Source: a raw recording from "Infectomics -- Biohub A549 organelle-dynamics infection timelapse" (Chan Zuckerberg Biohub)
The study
A collection of live human lung adenocarcinoma A549 cells carrying fluorescent organelle reporters, imaged in 3D over time by combined label-free and light-sheet microscopy, with or without flavivirus. With this marker, six fields were filmed of uninfected cells (well B1) and six of cells given Zika virus at MOI 5 (well B2).

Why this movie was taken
It is one Zika field from well B2, not chosen for what it shows; fields of one well may overlap. Top panel: fluorescence, green = TOMM20 (mitochondria), magenta = mCherry viral infection sensor. From general knowledge, not the record, such sensors are anchored in the endoplasmic reticulum and enter the nucleus once cut by the viral protease. Bottom panel: label-free phase of the same field, a single plane. 66 frames, 30 min apart, 3.5 to 36 h after infection (taking the archive's 'hours post perturbation' as the first frame); 0.186 µm per pixel. Fluorescence is a projection that may miss part of the cells' depth, shown at gamma 0.7 with fixed contrast; the brightest parts can saturate. Bleaching, drift and focus are uncorrected.

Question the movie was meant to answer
Do the mitochondria, the sensor's brightness and location, and the cells' shape and number change over time after Zika virus is added, and if so when and in which cells?

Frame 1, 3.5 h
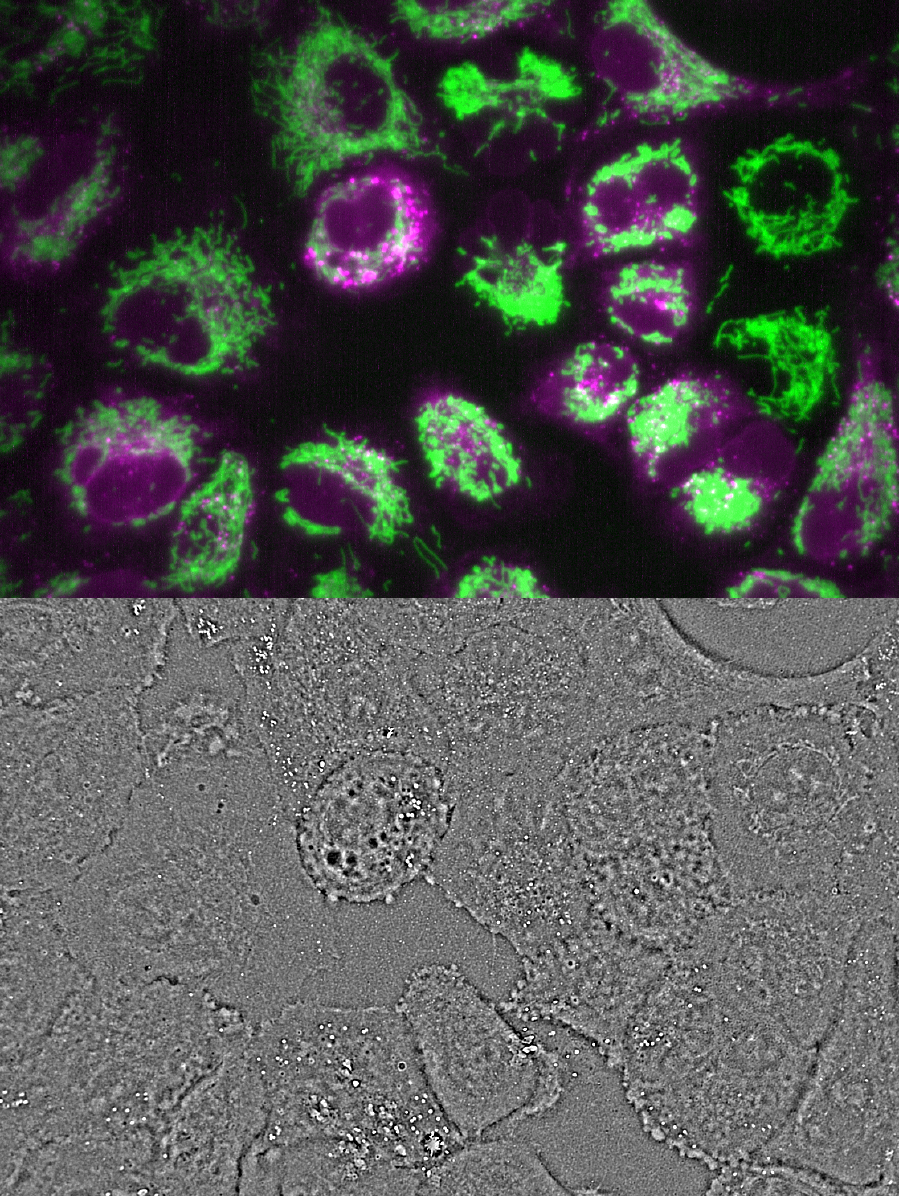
These A549 lung carcinoma cells grow as a patchy sheet, each wrapping a mitochondrial network, marked by TOMM20 in the outer membrane, around its nucleus. Fusion, fission and transport along microtubules normally keep that network in balance. Zika virus replicates its RNA on remodelled ER membrane, and its NS2B-NS3 protease cuts viral polyprotein and some host proteins. The sensor should report that protease by moving from ER to nucleus, so the movie can ask whether infection precedes mitochondrial or cell-shape changes.

At 3.5 h the cells already differ. Many flat cells hold long, separate mitochondrial tubules, while several in the central cluster have brighter, densely packed mitochondria beside or around the nucleus. Sensor level also varies: two neighbours on the cluster's far side show almost none, so they may be unable to report infection. Elsewhere sensor lies mostly in the cytoplasm, rims several nuclear envelopes and gathers in bright puncta, possibly lysosomes or aggregates. Most nuclei are no brighter than the cytoplasm around them, so only a later rise within a cell would argue for cleavage. One rounded, vacuole-filled cell has the brightest sensor, but stress or overexpression could explain it as well as infection.

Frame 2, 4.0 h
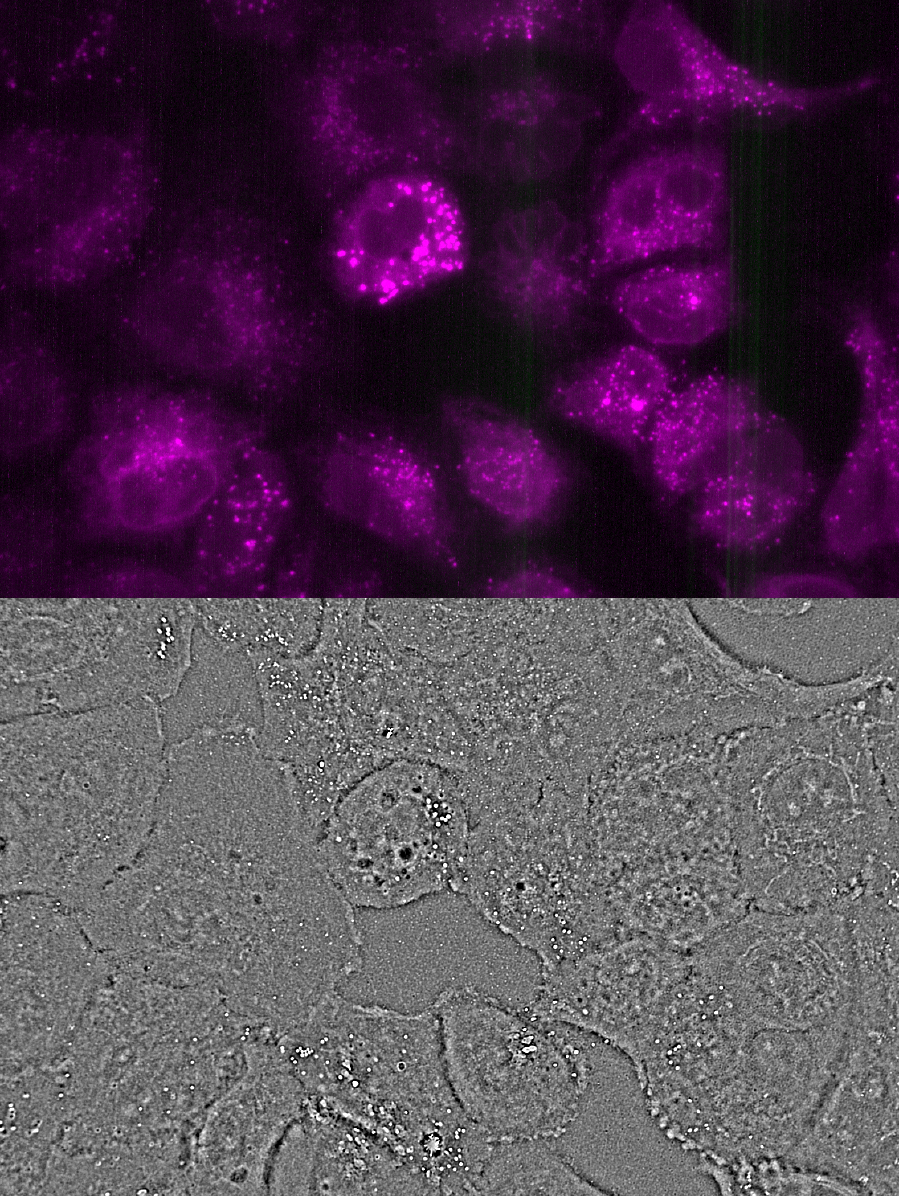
The cells almost certainly still have their mitochondria. TOMM20 disappears from every cell at once, including the two without sensor, while phase shows the sheet still intact, with nuclei and cell borders in place. Mitophagy or death would not strip every outer membrane within 30 minutes, so this is a lost fluorescence exposure, and mitochondrial state cannot be judged here.

The sensor remains mainly in the cytoplasm. Perinuclear haze and rims around several nuclei fit an ER and nuclear-envelope pool, and scattered puncta are probably lysosomes or aggregates. Nuclei are mostly no brighter than the surrounding cytoplasm, so there is no convincing cleavage yet, as expected before much viral protease accumulates. The vacuolated cell survives with large, bright puncta crowded to one side of a darker nucleus, which favours sensor build-up or stress over protease release.

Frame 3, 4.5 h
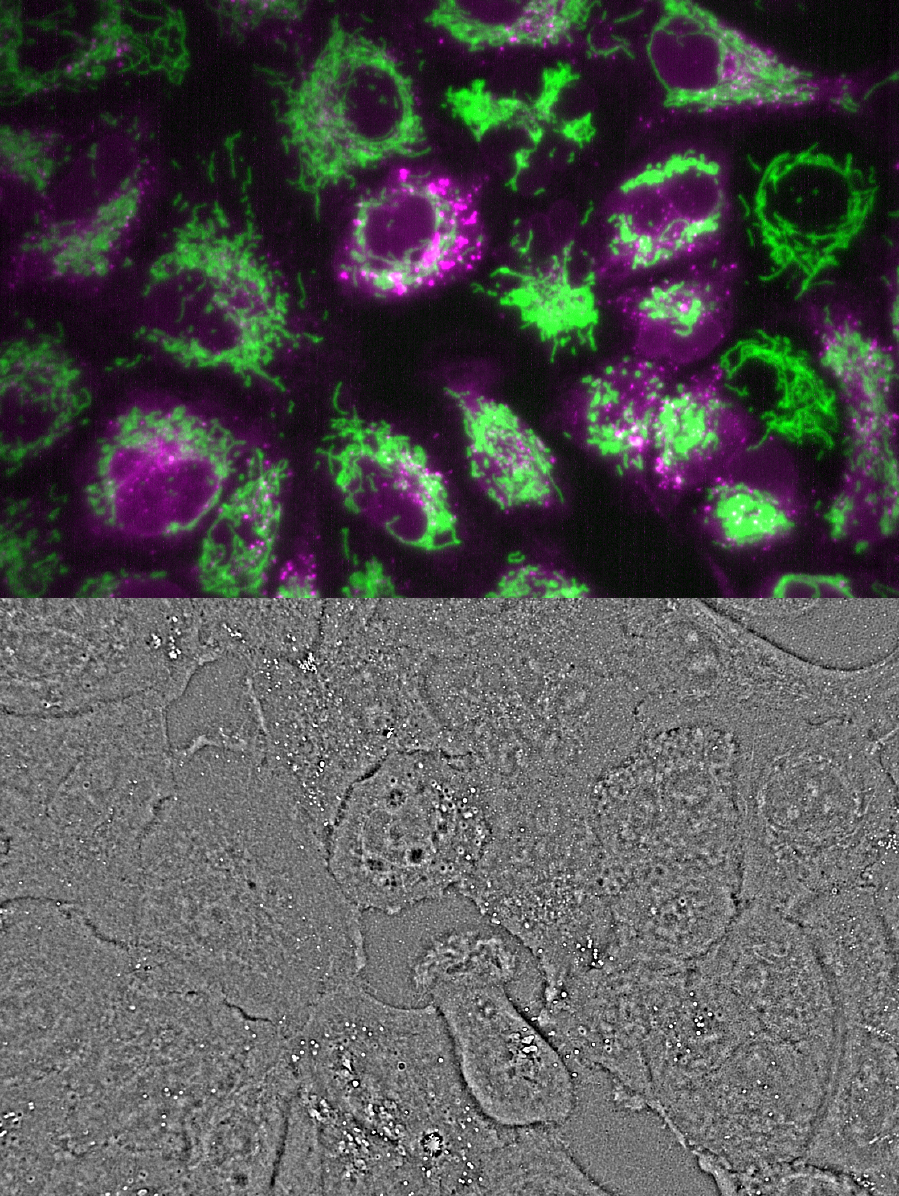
The mitochondria were there throughout: TOMM20 returns in every cell with networks still organised around the nuclei, confirming that the 4.0 h loss was a missed exposure. The two sensor-poor cells keep long, connected tubules. One cluster cell has short, rounded pieces and several neighbours have dense clumps, but such differences existed at 3.5 h, so they cannot be attributed to the virus.

The clearest change is cell movement. A compact cell beside the central gap pushes a narrow neck and a broad, ruffled front into the open space within 30 minutes. Faint sensor enters the front, while most mitochondria stay in the cell body, with a few tapering toward the neck. This is probably actin-driven lamellipodial spreading, ordinary for A549 cells at a free edge.

Sensor still shows no convincing shift into nuclei. The vacuolated cell retains a ring of mitochondria inside its bright puncta, so it is not visibly collapsing.

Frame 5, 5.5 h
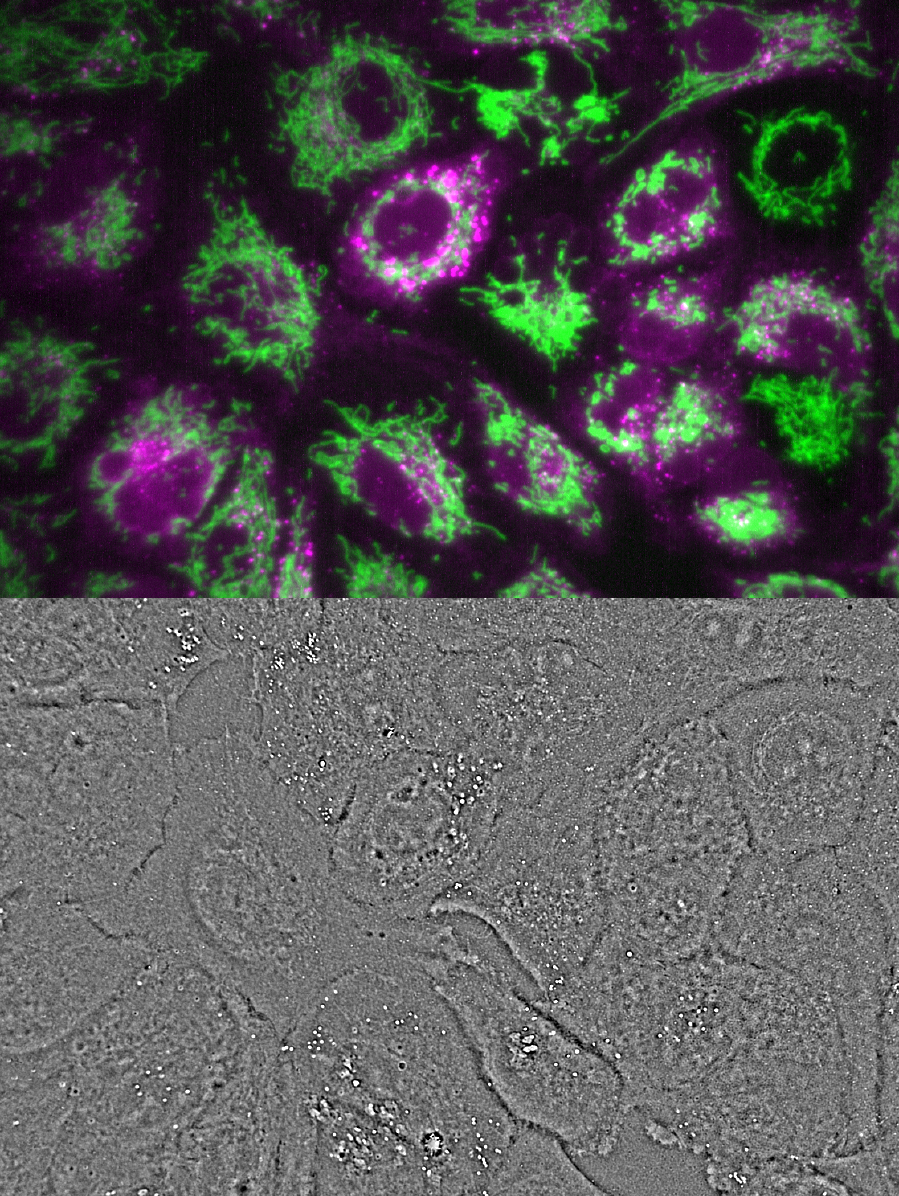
The cells are mainly rearranging within the sheet. The compact cell's ruffled front proves short-lived: by 5.0 h it has withdrawn its neck, reopening the gap, while its body broadens toward the free space behind it. By 5.5 h most of the central gap is covered, largely by the flat neighbour, whose faint sensor haze now crosses it. Competing actin protrusions and contractions at free edges would explain this without infection.

A sensor-bearing neighbour moves between the two sensor-poor cells. The lower one shifts, and its mitochondrial arc becomes a dense mat of still-long tubules, so this is probably repositioning rather than fragmentation.

The vacuolated cell has fewer conspicuous large vacuoles and a fainter border, as if flattening, though focus may contribute; its bright puncta still surround a dim nucleus. In another cell, sensor concentrates beside the nucleus between two rounded lobes. That could be ER crowded into a nuclear fold, or early ER remodelling, but it is not nuclear entry. No nucleus yet shows a clear cleavage signal.

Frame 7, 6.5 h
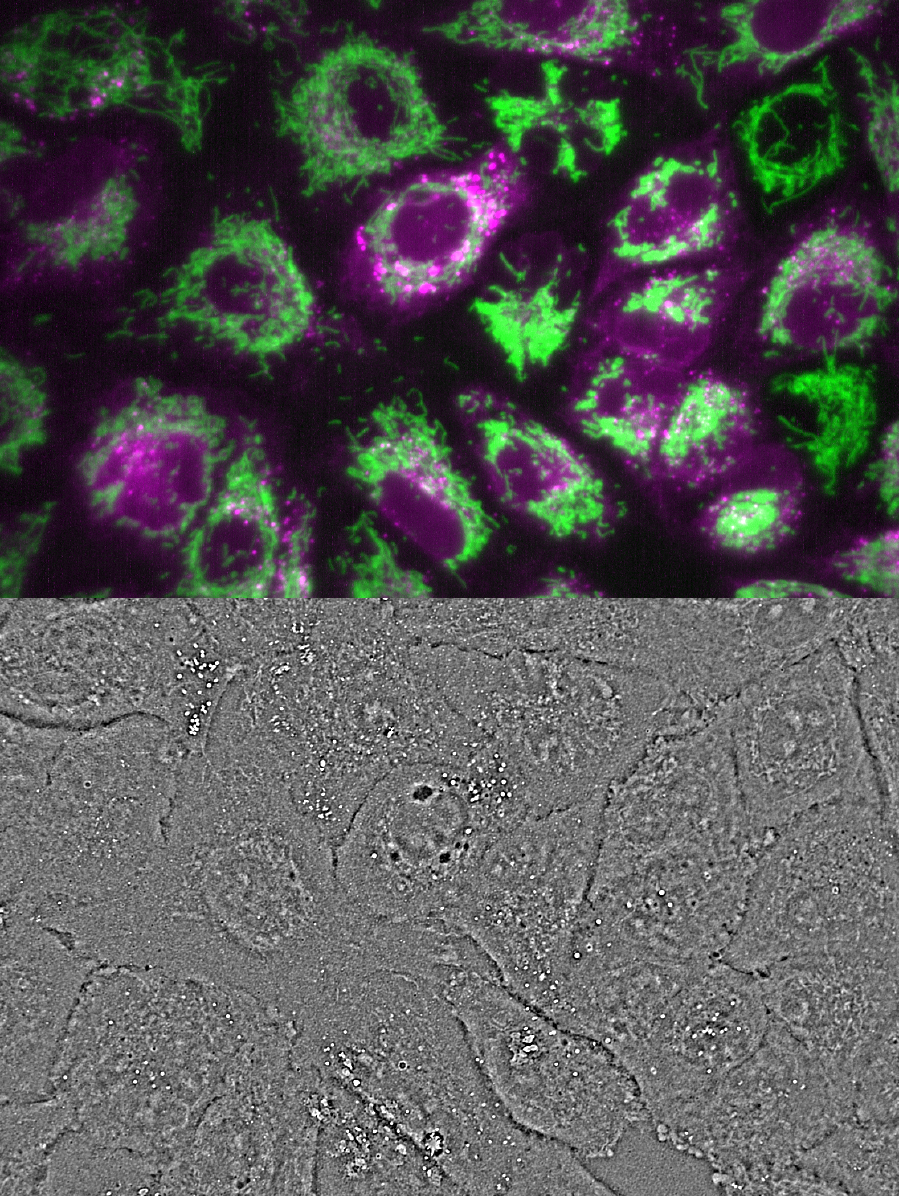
The cells keep closing gaps and rearranging their interiors, with no clear sign of viral protease. A free patch among the upper-left cells is covered by 6.5 h, and the compact cell's ruffled edge has settled against its neighbour, as expected of ordinary spreading.

The lower sensor-poor cell opens its dense mitochondrial mat by 6.0 h, then draws it into a crescent beside a dark, probably nuclear area. Its tubules stay long, which supports repositioning, probably along microtubules, over fragmentation.

The compact cell also clears mitochondria from over its nucleus. A flat neighbour's nucleus now looks smoothly filled with sensor, but its mitochondria moved aside too, so unmasking may explain this.

In the bilobed cell, the concentrated sensor patch spreads into a broader haze overlapping the nucleus. This favours transient ER crowding over lasting remodelling, though a projection cannot exclude some nuclear entry.

The vacuolated cell again shows large, sharp vacuoles around its nucleus, so the earlier suggestion of flattening was probably a focus effect.

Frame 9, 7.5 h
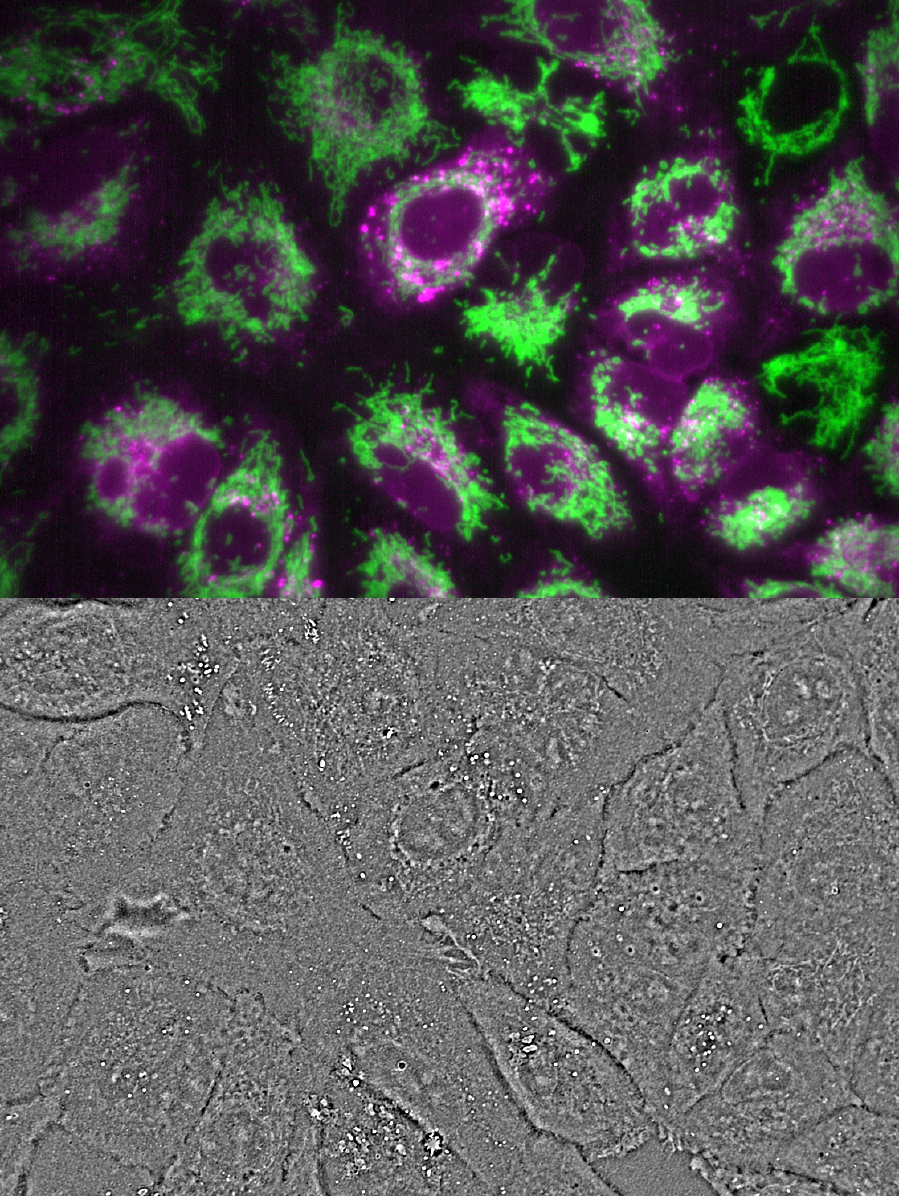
The cluster cells are reorganising their mitochondria while the sensor still gives no clear protease signal. In the cluster's upper cell, thick clumps open into a ring of short, often rounded pieces. The cell below gathers its mitochondria into a cap along one side of its nucleus. Fission or swelling could shorten the tubules, but similar pieces existed at 4.5 h and both sensor-poor neighbours keep long tubules, so local stress is as plausible as infection.

The bilobed cell again concentrates sensor between two smooth lobes. The patch therefore recurs, which weakens the idea of brief crowding and favours ER held in a nuclear fold, though early viral remodelling remains possible. Several nuclei look clearer and evenly filled, mainly where mitochondria have moved aside.

The vacuolated cell's large vacuoles are no longer visible by 7.5 h, perhaps through focus, and its bright puncta spread toward one end. The flat left-hand cells keep their spread mitochondrial networks; the blurred object in phase above them shifts between frames without any matching change in sensor or TOMM20, so it is more likely loose material than a cell protrusion. No cell visibly dies.

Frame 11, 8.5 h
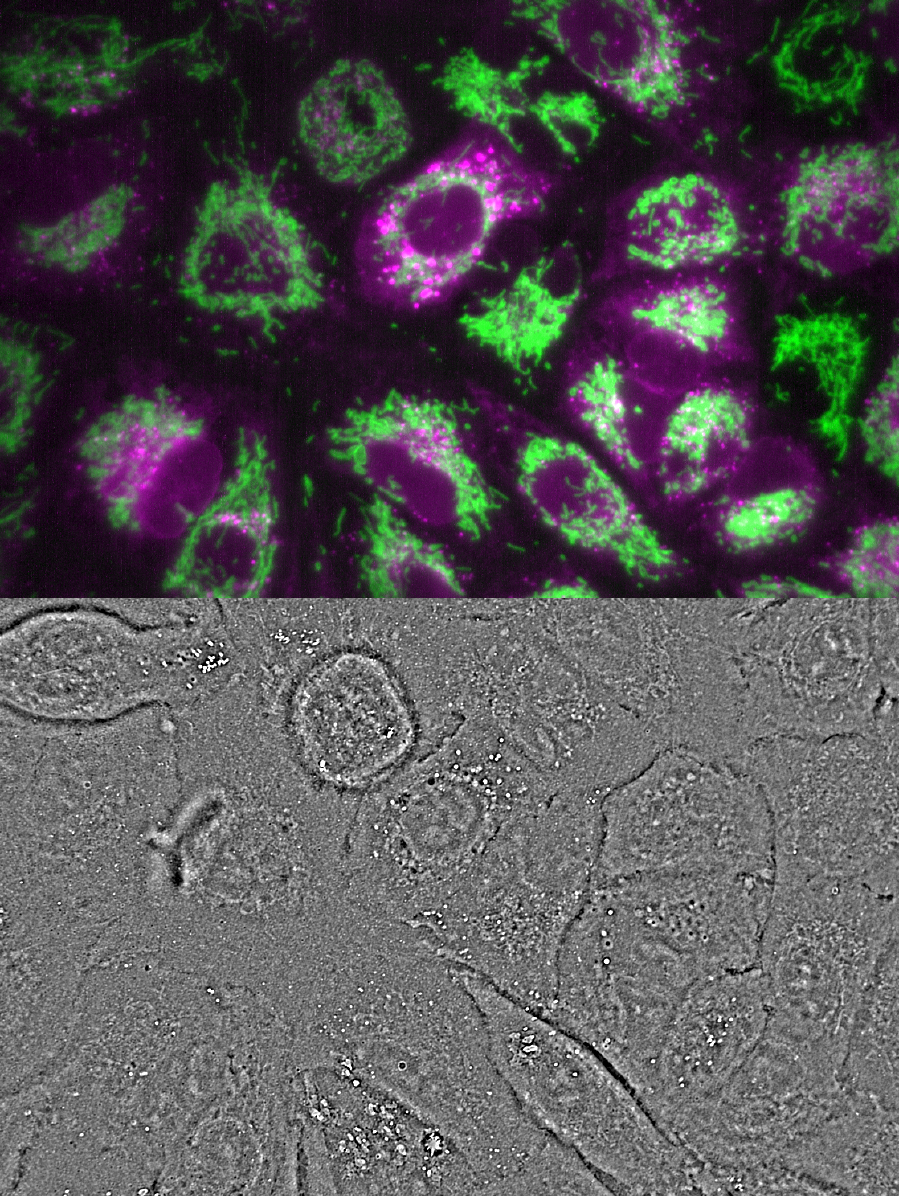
A flat cell beside the vacuolated one is probably entering mitosis. At 8.0 h it was still spread, with mitochondria fanned over its centre; by 8.5 h it has rounded into a refractile ball, and its mitochondria surround a small dark core where condensed chromosomes would exclude them. In dividing cells, adhesion loss and cortical actomyosin tension drive such rounding within minutes. Detachment or death could look similar, but the smooth outline and absence of blebs favour mitosis; two daughters would settle it.

In the cluster's upper cell, many short mitochondria now appear as small rings. This supports swelling or tubules curling into "donuts", which elsewhere accompany oxidative stress or depolarisation, but one cell cannot implicate the virus. The lower sensor-poor cell draws its crescent into a tail, its tubules still long.

In the bilobed cell, sensor rims the nuclear envelope and shows that the large lobe is itself pinched, while mitochondria and sensor now cover the small lobe. No nucleus gains sensor convincingly.

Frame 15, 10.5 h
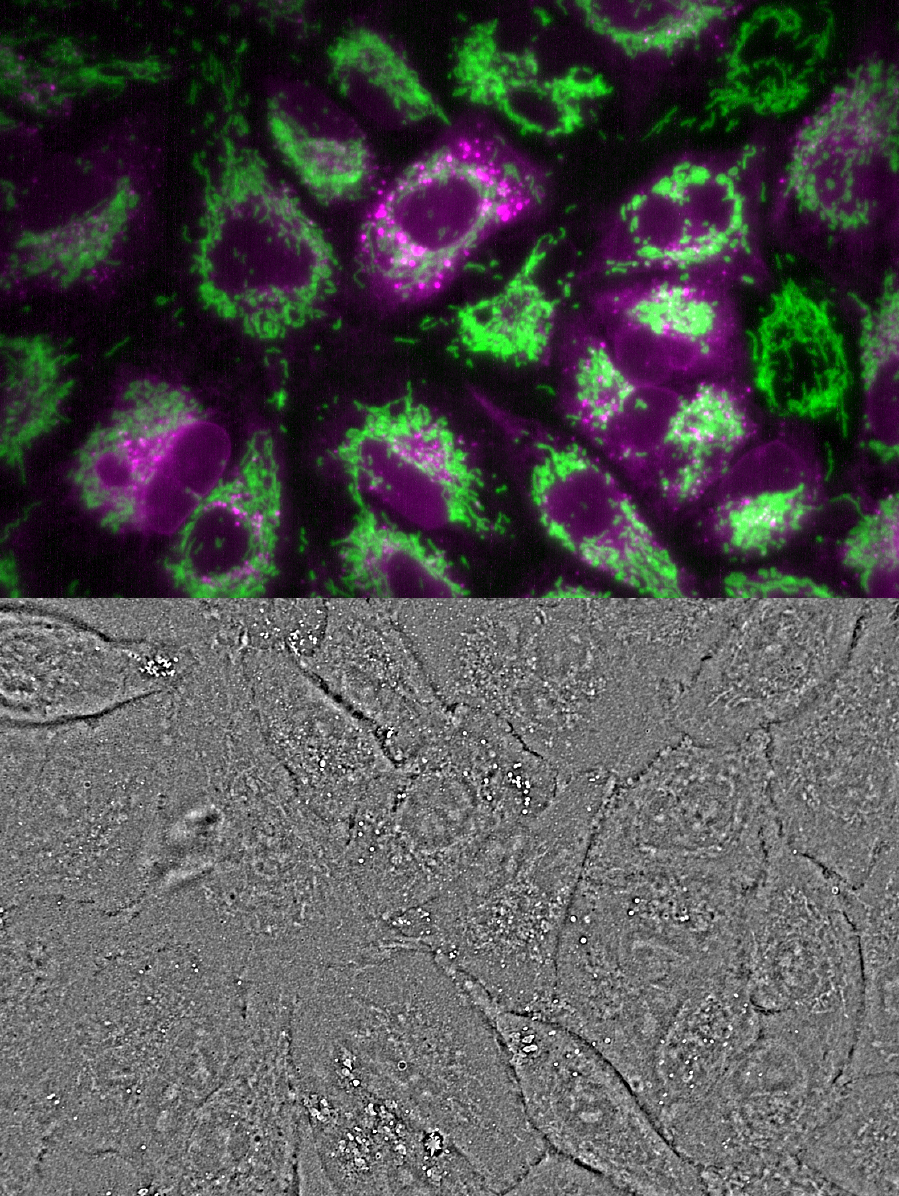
The rounded cell completes mitosis, confirming the earlier reading. By 9.0 h it has split into two small, smooth daughters, each with TOMM20-marked mitochondria, so both inherit part of the network. They elongate by 9.5 h and are flat by 10.5 h, presumably as adhesions re-form and cortical tension falls. At least this cell can still divide, though whether it is infected is unknown.

The lower sensor-poor cell unrolls its mitochondrial tail into a ring of long tubules around its nucleus, so the crescent was reversible repositioning. In the cluster's upper cell, mitochondria clear from two rounded, probably nuclear areas, while short and rounded pieces persist at the rim and between them; damage has not visibly spread to the whole cell.

The bilobed cell's small lobe reappears by 9.5 h, so it had only been covered. Sensor outlines it and both halves of the pinched large lobe, so this nucleus is lasting multilobed and the sensor patch sits in the cleft between lobes. Sensor still lies beside or between nuclei, with puncta clustering at one end of the vacuolated cell, giving no convincing protease signal.

